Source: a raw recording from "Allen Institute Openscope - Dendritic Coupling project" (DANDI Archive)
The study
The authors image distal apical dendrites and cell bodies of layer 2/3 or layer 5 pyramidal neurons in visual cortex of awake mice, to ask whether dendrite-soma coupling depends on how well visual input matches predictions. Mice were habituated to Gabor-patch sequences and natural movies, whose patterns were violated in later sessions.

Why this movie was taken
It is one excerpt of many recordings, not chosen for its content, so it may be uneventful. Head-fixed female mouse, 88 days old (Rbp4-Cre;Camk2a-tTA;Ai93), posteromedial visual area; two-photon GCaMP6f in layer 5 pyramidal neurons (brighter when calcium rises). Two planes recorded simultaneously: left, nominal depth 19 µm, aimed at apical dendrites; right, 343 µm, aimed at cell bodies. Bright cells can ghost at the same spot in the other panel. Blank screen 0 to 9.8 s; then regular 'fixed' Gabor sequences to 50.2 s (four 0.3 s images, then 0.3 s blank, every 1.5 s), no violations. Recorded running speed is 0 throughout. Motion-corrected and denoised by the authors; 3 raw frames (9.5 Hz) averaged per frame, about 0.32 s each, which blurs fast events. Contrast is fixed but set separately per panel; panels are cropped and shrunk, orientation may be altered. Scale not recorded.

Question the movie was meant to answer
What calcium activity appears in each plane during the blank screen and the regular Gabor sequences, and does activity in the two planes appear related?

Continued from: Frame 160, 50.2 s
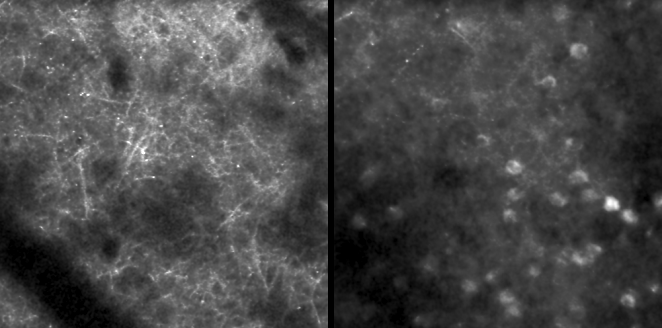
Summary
Layer 5 pyramidal neurons receive feedforward drive mainly near the soma and much long-range feedback on their superficial tufts. From other work, back-propagating spikes can link these compartments, while dendritic spikes can let tufts act partly alone. Here GCaMP6f showed sparse, shifting calcium events throughout. On the blank screen, a lower-edge soma and two superficial processes lit at 1.6 s, a V-shaped dendrite at 4.4 s, and one soma burst from 6.6 to 7.9 s. During the Gabor sequences, different cells and branches took turns: the V again at 14.2 s, several dendrites from 19.9 s, two somata at 23.7 and 24.0 s, and an upper soma with a lower-cluster cell at 32.8 s. The most concerted activity spanned both planes at 37.2 to 37.6 s and had largely collapsed in the dendrites by 37.9 s. One soma then burst at 41.0 and 42.3 s, and its neighbour at 44.8 and 46.4 s, each apparently stacking new calcium on uncleared calcium. Thin processes usually cleared faster than somata, probably because of their higher surface-to-volume ratio. By 50.2 s the dendrites were near baseline and one soma was still raised.

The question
The movie answers this partly. Both planes show sparse activity during the blank screen and the sequences, at similar rates, and onsets do not lock to the 1.5 s cycle; with one short blank period and no violations, weak or cell-specific visual drive cannot be excluded. Activity in the planes does appear related: onsets tend to fall in the same 0.3 s frame (rank correlation about 0.5 with matching-position crosstalk removed, at most 0.22 when one plane is shifted in time). Some dendrite-soma pairs recur: the lower-edge soma with the curved and descending processes (1.6, 37.6 s), a hazy soma with the central dendrite (35.0, 37.2 s), and the late-bursting soma with the upper-vessel dendrite (faintly at 24.0 and 44.8 s, strongly at 46.4 s). Other strong somatic bursts lacked visible tuft partners (6.6, 30.0, 33.1 s), and some dendrites lit without a repeatable soma (14.2, 38.5, 49.2 s). The imaged tufts and somata only partly overlap, so missing partners do not demonstrate uncoupling, and recurring ones could share input rather than a cell body.

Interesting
1. One V-shaped dendrite lit along both arms, briefly, at 4.4, 14.2 and 49.2 s, with different deep partners or none. This suggests a stereotyped, branch-wide event, either back-propagation from an unseen soma or a dendritic spike. I am confident of the repeat, unsure of its origin; in primary visual cortex almost all tuft events also appear in the soma [PMC6974354], which favours the first. Tracing it to its soma and imaging both at full frame rate, with and without local NMDA-receptor block, would help.

2. Two neighbouring somata seem to recruit particular superficial branches weakly in weaker bursts and strongly in the strongest one. In other recordings about 40% of layer 5 somatic events fade before the tuft, mostly small ones [PMC6974354], so burst strength may gate tuft entry here. Few events support this; confidence is moderate for the late-bursting cell, low for the other. A z-stack to trace branches, then graded single-cell stimulation, would test it.

3. Those two neighbours burst at different times, at 41.0 and 42.3 s and then 44.8 and 46.4 s. They may have different inputs or inhibit each other through interneurons; chance is also plausible, and I favour neither. Longer recordings with shuffled controls, then stimulating one cell, would separate these.

